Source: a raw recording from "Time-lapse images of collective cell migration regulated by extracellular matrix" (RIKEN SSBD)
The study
The authors seed human bronchial epithelial (NHBE) or MDCK cells sparsely or as stencil-shaped patches and test how extracellular matrix affects collective migration. Conditions across the collection include a printed fibronectin zone or none, a Matrigel cover or none, and Matrigel locally carved with magnetic beads before imaging.

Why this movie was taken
It is the no-cover counterpart to a recording of dispersed NHBE cells under growth factor-reduced Matrigel. Primary NHBE cells were seeded sparsely on a dish in medium with no Matrigel cover. Single panel, greyscale phase contrast, with no fluorescent marker shown; 40x objective, 0.566 µm per pixel, field 362 x 272 µm. There are 323 frames, 5 min apart, from 0 to 26 h 50 min, on a Keyence BZ-X700 with a stage-top incubator. Time 0 is the start of recording; the delay after seeding is unknown. No stimulus during recording is documented. The original file names include "DQ", possibly dye-quenched collagen, but whether this dish held any is unknown. One fixed contrast (gamma 0.8) is used throughout. It is one field of one dish, so cells can enter or leave the view.

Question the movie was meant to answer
How do sparsely seeded NHBE cells behave over about a day without a Matrigel cover, in shape, movement, number and contact with one another?

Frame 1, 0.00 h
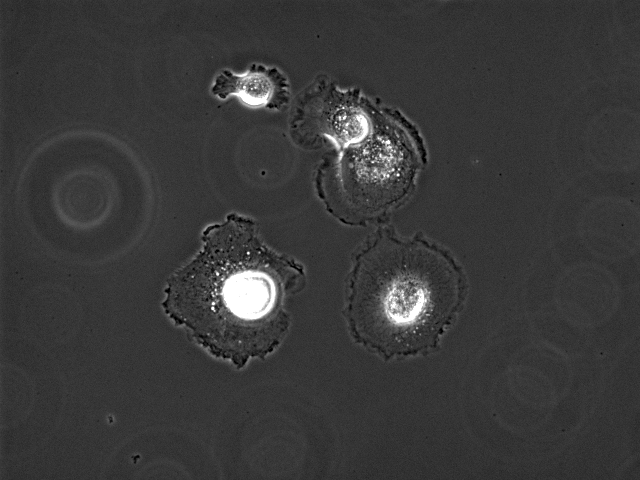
These are primary human bronchial epithelial cells, basal-like airway cells that in the body sit on a basement membrane and divide and migrate to repair the lining. On a dish, integrins grip adsorbed matrix proteins while actin polymerisation pushes out a thin lamellipodium. Myosin contraction moves the cell body, and cadherin junctions can link cells that meet. With no Matrigel overhead, adhesion is limited to the dish and to neighbours, so the movie asks how such cells spread, move, divide and associate over a day.

At the start the cells are already attached and at different stages of spreading or polarisation. One has a nearly radial "fried-egg" form about 65 µm across, its thin lamella ringed by a dark, ruffled edge with no dominant front. The smallest cell keeps a thick, phase-bright body and extends ruffled protrusions at opposite ends. Two cells are pressed together or overlapping, with a bright seam between them, and their lower edge just reaches the radial cell; whether junctions have formed cannot be told. The remaining well-spread cell carries a very refractile sphere about 30 µm wide, either a rounded cell lying on top or its own thick body. Active ruffling suggests that most are viable and motile.

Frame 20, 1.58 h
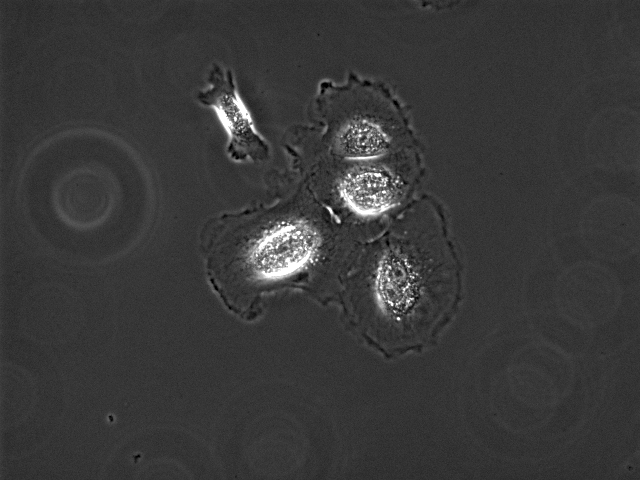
The separate spread cells are gathering into a four-cell cluster, through exploratory motility that turns into lasting contacts. The upper partner of the original pair touches the small cell at 0.25 h, but both pull back by 0.50 h. That partner contracts to a compact body, then respreads by 0.83 h with a straighter boundary against its neighbour. The cell with the refractile sphere reaches the group at 1.08 h, extends a long protrusion along it by 1.33 h, and lies flattened against it by 1.58 h. The sphere becomes an oval, granular body and no extra cell emerges, so it was most likely the cell's own thick body.

Ruffling persists mainly on outward-facing edges, consistent with contact inhibition of protrusion, probably through cadherin adhesion suppressing Rac at the contacts; neither is labelled here. The small cell stays apart, stretched into a spindle with ruffles at both ends, perhaps pulled by competing fronts. No division is seen; these five cells persist, while another just enters at the edge.

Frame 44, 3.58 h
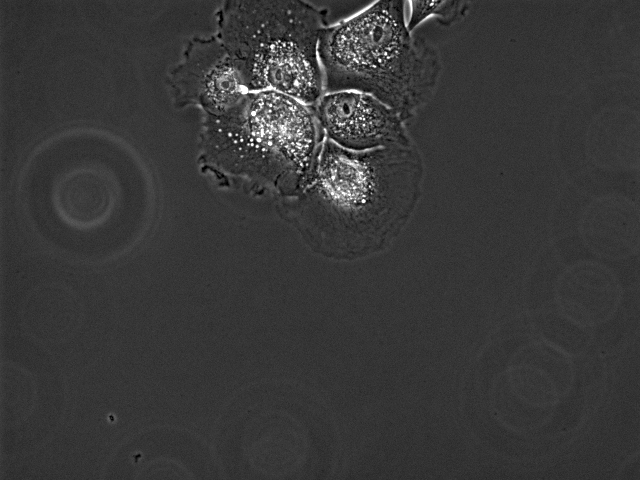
The group is becoming a six-cell, motile epithelial island, and joining it does not make the cells stop. At 1.83 h the cell with the thick body touches the spindle-shaped cell, and within 5 min it pulls in its lamella and rounds up, leaving fine retraction fibres. By 2.25 h it is respreading as one cell, so this is contraction and detachment, probably myosin-driven and perhaps triggered by the contact, rather than division. The spindle-shaped cell also pulls back, then joins and is flat by 2.58 h, its nucleus and nucleolus now plain. The founding radial cell, flattened too, shows two nuclei by 2.25 h.

A newcomer meets the group by about 2.92 h and is flush with it by 3.58 h, with a seventh cell beside it only partly in view. Several cells have moved about 65 µm in 2 h toward that newcomer; whether it attracted them is unknown. The original pair slide past each other, so contacts remain fluid. Phase-bright seams now sharpen between cells and small gaps close by 3.58 h, suggesting tightening borders, though junction proteins are unseen. Lamellae still face outward.

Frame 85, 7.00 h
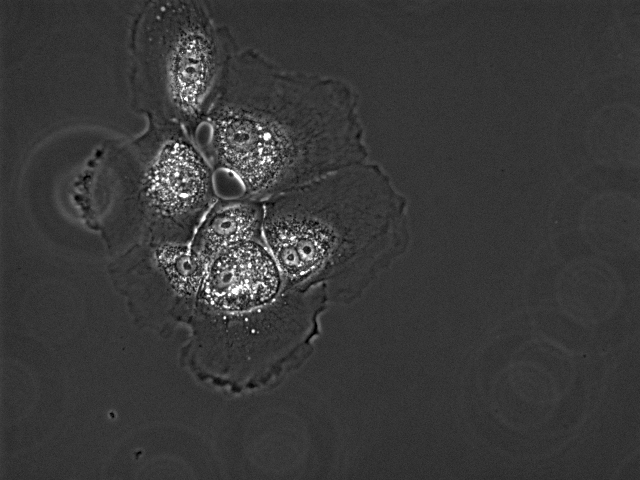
The island migrates and remodels while holding together. It shifts about 60 µm away from the side the newcomer came from, turning partway counterclockwise. The former partial neighbour is fully in view and spread by 5.33 h, making seven cells. One cell trades its outward-facing edge for an interior position by about 4.75 h, as its neighbours meet outside it, so borders still rearrange.

A small opening appears by 5.92 h between two cells whose lamellae reach in opposite directions. It is a slit with two rounded ends by 6.42 h, closes to a bright seam at 6.58-6.75 h, then reopens. By 7.00 h there are two rounded, bright-rimmed openings, the larger about 18 µm across. Opposed traction probably pulls this border apart and contact re-forms when it eases, while actomyosin tension may round the rims; a fluid-filled pocket is less likely but possible.

The founding radial cell, already binucleate, contracts at 5.33 h, then flattens and shows its two nuclei again by 6.42 h. No cleavage is visible, so it rounds and respreads without dividing.

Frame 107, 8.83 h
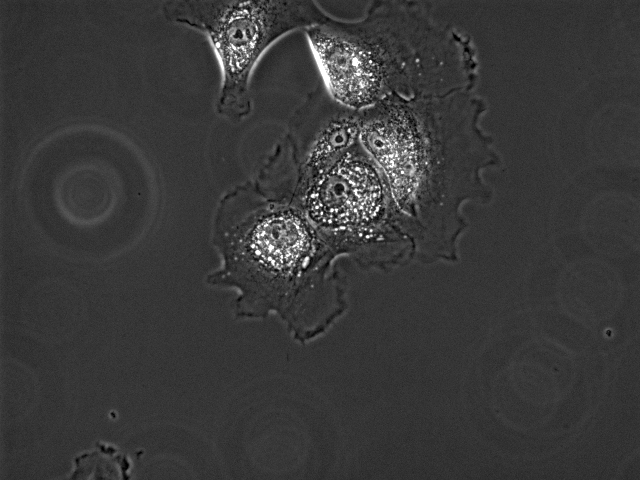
The island is tearing open from within, as cells pulling outward overcome one of their shared borders. The larger opening widens from about 18 µm to 40 µm by 7.33 h and about 65 µm only 5 min later, its sides drawn into taut, phase-bright edges, probably under actomyosin tension. Lamellae from the lower cells then ruffle into it, which favours bare dish over a fluid pocket.

The cell on the opening's outer side first stretches outward. By 7.92 h its lamella points along the lower cells instead, and by 8.25 h it has parted from the uppermost cell, the seventh to join and now spindle-shaped, leaving a C-shaped chain. It stays attached to the lower cells and is broadly respread by 8.83 h, so losing a contact does not mean lasting detachment. The spindle-shaped upper cell draws in its trailing process but keeps a thin bridge to its neighbour.

Meanwhile the lower cells travel roughly 80 µm and crowd together, partly hiding borders. No division is seen; only the ruffled edge of another cell reaches into view at the lower edge.

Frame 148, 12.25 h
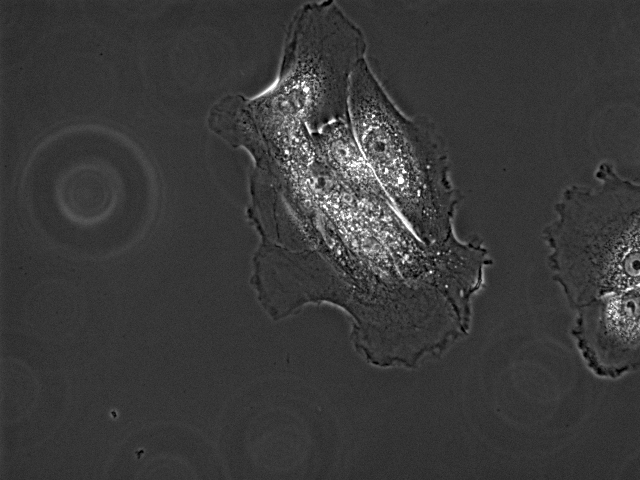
The torn island heals itself, so the break at 8.83 h was a reversible loss of contact. The spindle-shaped cell swings back toward the chain, and by 10.00 h it has rejoined, closing the opening.

Meanwhile the lowest cell abandons its outward front. Its edge becomes taut and phase-bright by 9.42 h, then a straight rear by 10.00 h, as its body moves about 50 µm into the group. Probably protrusion there stalls and myosin contraction takes over while neighbours hold on. By 10.50 h a broad lamella from the group fills the vacated side. Granular bodies now crowd and apparently overlap, so borders and the exact cell count are unclear.

The compact group shifts back fully into view by 11.67 h, then elongates by 12.25 h to roughly 210 µm, its cells lying side by side along a sharp seam with lamellae at both ends. This suggests shared polarity or opposed pulling.

No division is seen. A separate pair, already touching, enters nearby.

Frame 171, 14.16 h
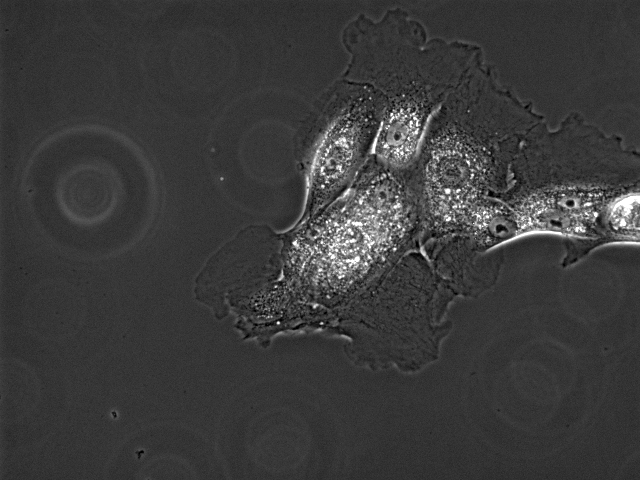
The island fuses with the incoming group, and contact redirects protrusion rather than stopping migration. Lamellae from both sides advance across a roughly 35 µm gap and meet by 13.17 h. The dark ruffles disappear where they touch, leaving a thin border at 13.50 h, as expected of contact inhibition of protrusion followed by adhesion, probably through cadherins.

The leading newcomer's nucleus then speeds up, covering about 60 µm toward the island in the next hour against about 27 µm in the hour before. Probably its new attachment provides traction while its rear contracts. The newcomers' ruffled lower margin collapses into a taut, phase-bright arc by 13.50 h, and ruffling continues along their upper free edge, joining the island's into one broad front by 14.16 h.

Inside the island, upper cells fan apart along bright seams. The supposed incoming pair belongs to a larger group, with three nuclei and a refractile body visible by 13.83 h. No division is seen.

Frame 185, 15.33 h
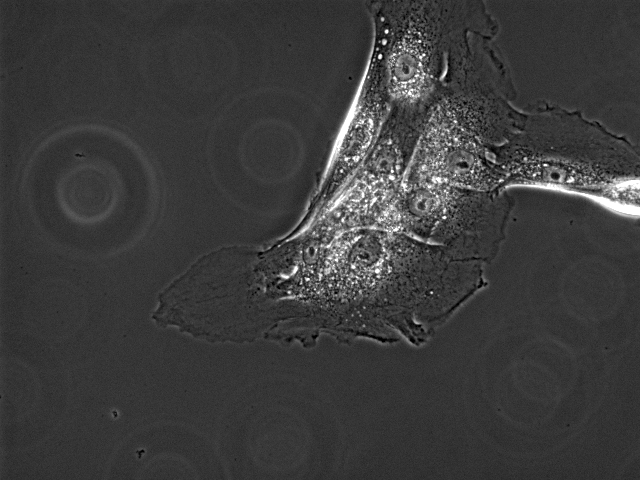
The fused group is now mixing its members while its free edges pull it into a three-armed shape. Two newcomers move into the island, their nuclei shifting about 45 and 60 µm. As they arrive, the neighbouring resident's large nucleus blurs and is lost from view by 15.16 h, so the cells probably overlap; phase contrast cannot show which lies on top. A straight, bright seam now separates them from the lower residents. The third newcomer lags, leaving a narrow neck to the island with a taut lower edge, probably under actomyosin tension.

Protrusion also shifts around the margin. The flank cell's side puts out a rounded lamella by 14.58 h, then loses it and becomes a long, phase-bright cable between 14.91 and 15.16 h. Meanwhile the upper cell advances about 37 µm away from the centre and the lowest lamella extends roughly 30 µm the opposite way, so opposed traction probably tightened this flank. The thick lower body flattens, exposing its nuclei. No division is seen.

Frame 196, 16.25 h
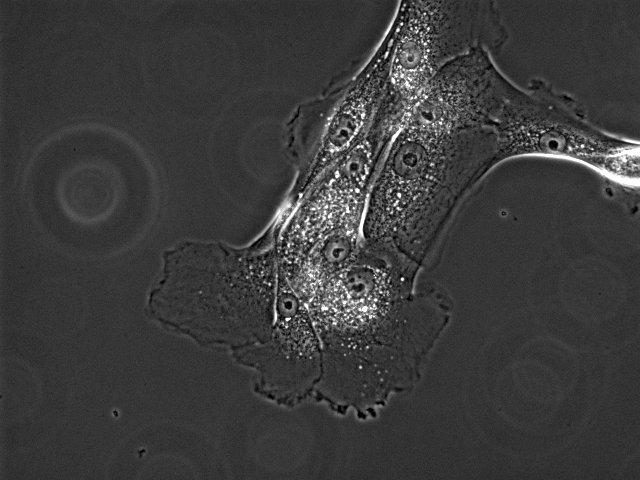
The island pulls its flanks taut while its lower cells lead away from the neck, so protrusion and contraction now occupy different parts of one margin. Ruffling on the side below the neck collapses within about 10 min, and by 15.66 h a smooth, concave arc spans from neck to lower cells; the upper side follows by 15.83 h. Such arcs usually mark actomyosin tension between adhesive anchors, though myosin is unseen here. Meanwhile the lower front ruffles forward about 40 µm.

The two newcomers split up, one nucleus moving about 54 µm deeper and the other about 35 µm upward. Between them a large, crisp nucleus appears by 15.83 h, probably the resident's that vanished earlier, which supports overlap. A bright seam then lengthens between this cell and the deeper newcomer. The third newcomer stays in the neck.

The opposite flank's cable is not permanent: a new ruffled lamella spreads beyond its upper part by 16.25 h. No division is seen.

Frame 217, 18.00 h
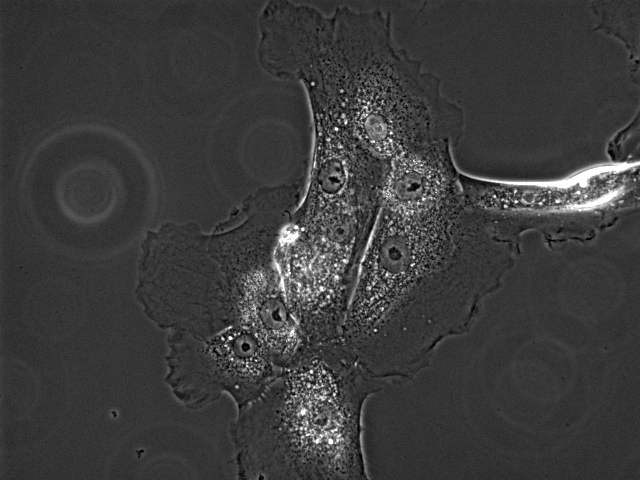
The fused island is being drawn out by its lower leader while the cells behind swap protrusive sides for contractile ones. The leader's nucleus travels about 60 µm outward by 17.16 h, then slows to a few micrometres per 20 min by 18.00 h. Its flanks turn concave and the link narrows, but no detachment is seen; neighbour contacts probably resist its traction. Several upper residents' nuclei follow by about 40-55 µm, so the pull may spread through junctions, though independent crawling would look similar.

The cell in the neck reverses its sideways polarity. A lamella emerges below its taut lower edge by 16.83 h, the upper side ruffles again at 17.16 h, then straightens into a phase-bright cable by 17.66 h. Probably Rac-driven protrusion and myosin contraction exchange sides. The adjoining island flank likewise replaces its arc with a broad ruffled lamella, so tension there was reversible. The opposite flank's new lamella collapses by 17.16 h. No division is seen.

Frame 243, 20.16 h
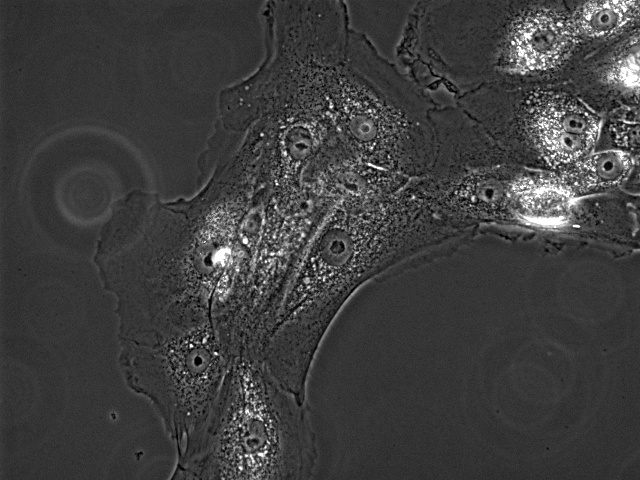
A second, larger group of cells joins the island through the neck, turning a narrow link into a broad sheet. The neck cell's taut upper edge gives way to a ruffled lamella by 18.75 h, while its lower side pulls into a smooth arc, another swap of protrusive and contractile sides. By 19.41 h its lamella bridges to the island and meets the newcomers' lamellae. The notch is mostly filled by 20.16 h, with dark ruffles and small openings only where the last margins meet. Newcomer nuclei, including a close pair probably in one binucleate cell, follow their lamellae in; a thick, refractile second cell sits behind the neck nucleus.

Meanwhile the island's lower nuclei shift roughly 30-50 µm away from the newcomers, and its outer flank spreads that way. The opposite flank's lamella shrinks from 19.83 h into a concave, phase-bright arc, so it probably becomes a contractile rear. The long internal seam dims, perhaps as those cells flatten. No division is seen.

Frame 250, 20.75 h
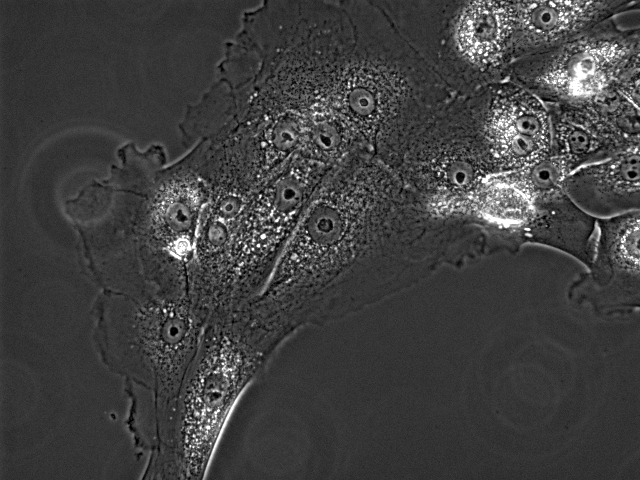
The joined sheet is closing its lower notch, so the arc on the island's newcomer-facing flank was not the lasting contractile rear I suggested. From 20.33 h a thin, ruffled lamella spreads along that taut edge from the neck side, leaving only its lower end bright and smooth at 20.50 h, and by 20.75 h one shallow front spans from the neck to the lower cells. Probably actomyosin tension relaxes there progressively and Rac-driven actin assembly takes over, perhaps helped by cells arriving through the neck.

The newcomers' binucleate cell moves in about 27 µm, and the upper openings close. Island nuclei shift the same way, while fresh ruffles spread from the outer and upper margins, so traction outward and arrivals behind could both contribute. The former leader turns back: its nucleus moves about 34 µm toward the island as its inner side becomes a taut, bright edge.

Inside, previously blurred nuclei sharpen and the seam brightens, probably as overlapping cells separate. No division is seen.

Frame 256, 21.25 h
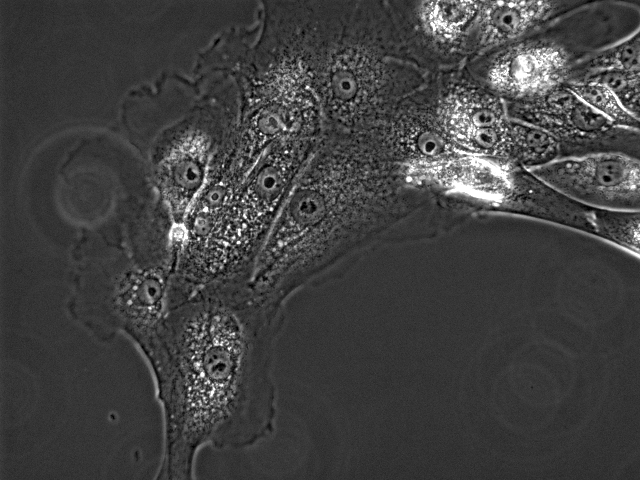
The arriving cells are pushing the joined sheet into a tighter pack, and the former leader switches its protrusive side. The binucleate newcomer and the neck cell each advance about 24 µm in 30 min, while most central island nuclei shift only 11-14 µm the same way. Crowding probably follows: the refractile neck cell lengthens along the margin, and the nucleus beside it is lost from view by 21.16 h, most likely overlapped.

The former leader's taut inner edge gives way to a small lamella by 20.91 h, a broad ruffled one by 21.25 h, while the outer margin beside it collapses into a concave, bright arc. Probably Rac-driven actin assembly and myosin contraction have traded places. Its outer neighbour's nucleus moves about 26 µm toward the group, with ruffles still facing outward.

Beneath the newcomers, ruffles disappear and separate edges join into one smooth arc, consistent with actomyosin tension, though outward traction from the island's upper lamellae could also draw these cells in. No division is seen.

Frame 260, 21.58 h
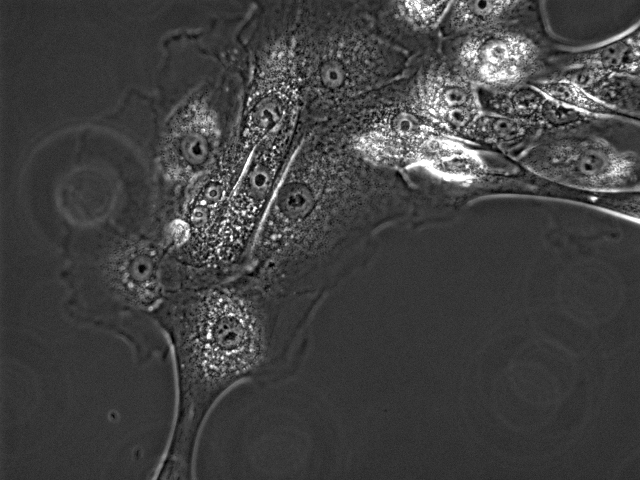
The newcomers keep driving into the sheet from one side while the former leader retreats into it from the other, so its middle is being compacted. The binucleate newcomer advances about 21 µm in 20 min and the former leader's nucleus about 19 µm, while central nuclei shift only 5-10 µm. The internal seams sharpen meanwhile, as expected if neighbours thicken where they press together. The refractile neck cell's front pushes roughly 28 µm inward while its rear lags, and small openings appear behind it and the binucleate cell, probably because trailing borders are being pulled.

The former leader's outward end contracts from 21.41 h into a narrow tail between two taut arcs. Its lamella slides up to merge with the island's, leaving a nearly continuous front across the notch.

Beneath the newcomers, thin ruffles emerge beyond the arc from 21.33 h, so the smooth edge reported earlier was not purely contractile. A different resident, higher on the outer flank than the leader's neighbour, shortens its tail beside a bright body, which rounds up; whether that is a small cell or shed material is unclear. No division is seen.

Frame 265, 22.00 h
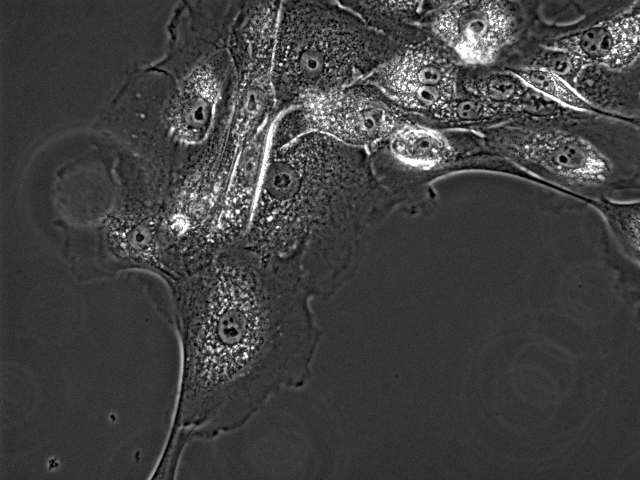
The former leader stops retreating and spreads again, while the newcomers keep squeezing the sheet's middle. Its nucleus shifts only about 4 µm, but from 21.66 h the taut edge on its newcomer-facing side gives way to a ruffled lamella, which extends roughly 25-30 µm to cover much of the tail by 21.91 h. The opposite edge stays a smooth arc, so probably Rac-driven actin assembly and myosin contraction occupy opposite flanks. The leader's outer neighbour, the outermost resident, withdraws its lower lamella by about 21.83 h, and its nucleus moves about 17 µm into the group.

The binucleate newcomer advances about 19 µm, against about 13 µm for two central residents. The cells beside the long seam narrow and their nuclei blur, consistent with thickening or overlap under compression.

The refractile neck "cell" now resolves into a granular front cell and a compact, bright-rimmed oval one, each with a nucleus, so the front and lagging rear I described were probably two cells. New bright borders outline the granular front cell where it meets the residents. No division is seen.

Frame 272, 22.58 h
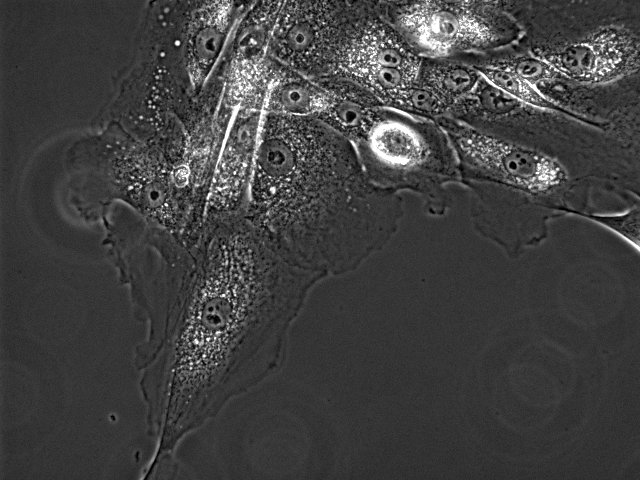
The newcomers are now overriding the central borders, while the sheet's free margins swap protrusive sides again. The granular front cell's single visible nucleus resolves into two by 22.33 h. The leading one advances about 15 µm in the next 15 min, against about 6 µm for the darker one, so two overlapping cells are more likely than one binucleate cell, and my earlier count was probably low. By 22.50 h granular cytoplasm extends past the bright seam, which stays visible, so this looks like overlap rather than simple intercalation.

The former leader's outer arc disappears under a ruffled lamella by 22.33 h, which reaches about 20 µm outward by 22.58 h, while its opposite margin straightens and draws in. Below the newcomers another lamella replaces the taut edge, briefly pulls back and extends again, consistent with shifting Rac-driven protrusion and myosin contraction. Residents beyond the seams travel 25-40 µm along them.

The oval cell rounds further, from poor adhesion, crowding or early mitosis; no division is seen.

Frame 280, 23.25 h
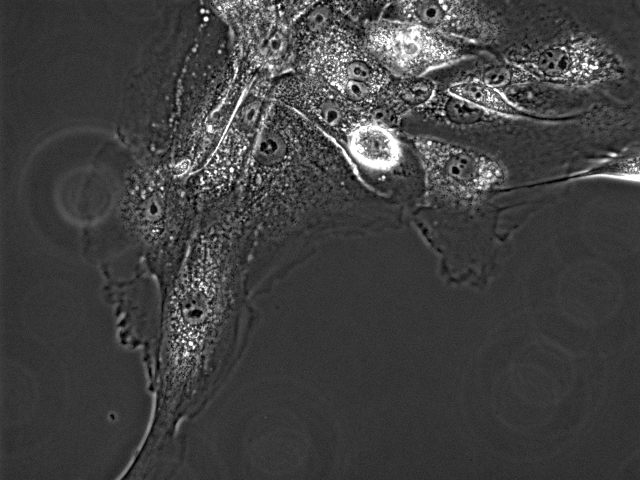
The sheet's lower notch turns from protrusive to contractile while newcomers keep packing in behind it. The ruffled lamellae along the large resident and the former leader draw back, by roughly 30 µm beside the leader, and by 23.25 h form a smooth, concave arc. The leader narrows as its nucleus moves about 13 µm outward, consistent with myosin contraction on its inner side and traction on the other, where ruffles remain.

The lowest newcomer's nucleus advances about 34 µm, against about 17 µm for the binucleate cell. Its lamella collapses to a shallow edge at 22.83 h, then extends a new tongue by 23.00 h while its rear shortens, so protrusion comes in bursts. Where newcomers meet the large resident, a phase-bright border lengthens to about 75 µm, probably thickened by compression or overlap.

The oval cell becomes almost spherical. A nucleus with a dark, nucleolus-like spot is still visible at 23.00 h, which favours crowding or weak adhesion over advanced mitosis; no cleavage is seen.

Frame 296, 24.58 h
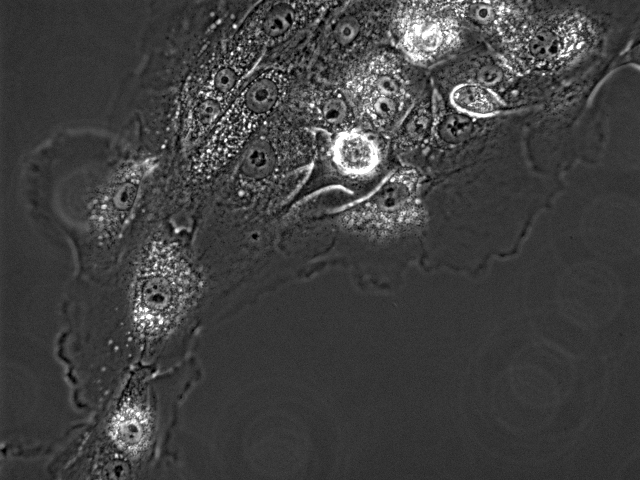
The sheet relieves its crowding at the centre as its margins become protrusive again, and it gains new cells through the former leader's tail. Binucleate newcomer retreats about 19 µm after 23.66 h, while the island's long seam fades and nearby nuclei sharpen, probably as compressed cells flatten. The lowest newcomer instead moves about 43 µm inward, bending the seams around the rounded cell.

The taut arcs give way to lamellae: a small, folding one below the newcomers at 24.16 h becomes part of a broad, ruffled front by 24.33 h, and the outer resident's side spreads too. Rac-driven actin assembly probably outpaces myosin contraction here again.

A granular cell appears along the tail from 23.91 h and advances about 27 µm, with a second nucleus behind it by 24.58 h. The tail was therefore probably a bridge to cells out of view, not just a contracting end. Lamellae then widen beside it, while the former leader's nucleus moves about 22 µm.

The rounded cell stays spherical without cleaving, further weakening the case for normal mitosis.

